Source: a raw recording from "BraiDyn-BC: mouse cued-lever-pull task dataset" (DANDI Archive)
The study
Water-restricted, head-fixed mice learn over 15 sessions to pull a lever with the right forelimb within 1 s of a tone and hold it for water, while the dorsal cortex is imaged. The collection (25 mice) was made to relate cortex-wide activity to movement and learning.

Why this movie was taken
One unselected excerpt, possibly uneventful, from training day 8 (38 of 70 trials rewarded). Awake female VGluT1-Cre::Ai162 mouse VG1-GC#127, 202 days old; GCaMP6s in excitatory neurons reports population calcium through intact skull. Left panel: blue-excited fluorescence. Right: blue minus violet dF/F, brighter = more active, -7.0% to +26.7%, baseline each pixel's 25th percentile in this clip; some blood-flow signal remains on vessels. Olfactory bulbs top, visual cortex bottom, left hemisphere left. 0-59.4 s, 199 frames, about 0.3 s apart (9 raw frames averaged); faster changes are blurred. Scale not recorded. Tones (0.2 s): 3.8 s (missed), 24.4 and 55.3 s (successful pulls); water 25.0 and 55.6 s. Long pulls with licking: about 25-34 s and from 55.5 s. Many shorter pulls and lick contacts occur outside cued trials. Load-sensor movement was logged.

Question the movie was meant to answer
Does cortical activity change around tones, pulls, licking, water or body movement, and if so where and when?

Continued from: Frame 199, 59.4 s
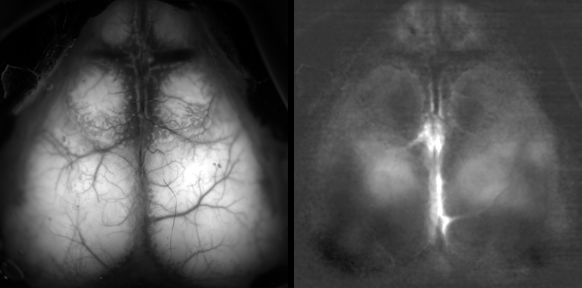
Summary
The dorsal cortex works as linked areas whose excitatory populations rise and fall largely in bilateral patterns, probably through shared thalamic, callosal and neuromodulatory input. GCaMP6s reports the pooled calcium, with some blood-flow and movement signal remaining.

For most of the minute no trial ran, but the mouse licked and pulled in short self-initiated bouts, and the cortex cycled with them. Sensorimotor troughs (19.8, 49.5 s) flipped within about 0.3 s into bursts of lateral and medial frontal cortex (20.1, 49.8 s; similar at 4.8 and 16.8 s). These four bursts lie within about 0.3 s of a lick-bout onset, though a weaker one (7.5 s) had no contact and many bouts began without one. Activity often then passed to anterolateral frontal cortex and paired parietal patches, probably limb or trunk somatosensory cortex, for the length of the bout. Visual cortex sometimes outlasted the other areas (15.6 s) and sometimes fell with them.

In both rewarded pulls, anterolateral frontal cortex rose with the first licks and pull (from 24.9 and 55.5 s), peaked within a second and faded. The parietal patches persisted longer, became stronger on the left (28.2, 58.2 s), and in the first pull declined gradually until about 33.6 s.

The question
Partly answered. Cortex clearly changes around licking and pulling. Frontal activity rises at 14 of 15 lick-bout onsets, and almost every frontal peak falls on a logged lick or pull. Parietal activity follows overall body movement (correlation of 2 s means about 0.75); visual activity does not. The same pattern occurs in rewarded and uncued bouts (43.5, 46.8 s), so neither tone nor water is required. The midline sinus signal also rises at every lick bout, so some movement or venous contamination of cortical signals remains possible.

No tone-specific response is established. The missed tone was followed by a late pull at 5.2 s with the 4.8 s burst at its start, so a tone-prompted movement is possible. At the third tone licking began almost simultaneously. Licking and pulling usually overlap; pulls without licks at 13.8–14.4 s went with strong parietal and left lateral activity, and licks without a pull at 2.3 s with frontal activity, a hint of separation. One missed and two rewarded trials are too few.

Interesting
1. Focal bursts follow troughs and often open a lick bout. This could be whisking or facial movement that begins with licking, or release from a synchronised quiet state. The timing is clear here, but the burst is neither necessary nor specific: another session of this mouse also has one without contact. Aligning many bursts to whisker video, pupil size and contacts, then silencing whisker thalamus, would test the cause.

2. The olfactory bulbs dim around most lick-bout onsets and tend to rise about 1–1.5 s after frontal cortex, so they are loosely coupled to behaviour rather than independent. Sniffing or licking-related breathing may drive them; bulb blood flow could contribute. I am confident of the different time course, but not of its source. Respiration recording and a calcium-independent fluorophore control would separate these.

3. Frontal activity fades while parietal patches persist longer during maintained pulling. Frontal cortex may help start movement while bodily feedback continues. The early frontal weakening recurs in long bouts of other sessions and another mouse, so confidence in it is good. The left parietal bias is less secure: long bouts in this mouse's other sessions do not share it consistently. Varying hold duration and lever load, delaying water to separate licking, and mapping forelimb cortex would test this.

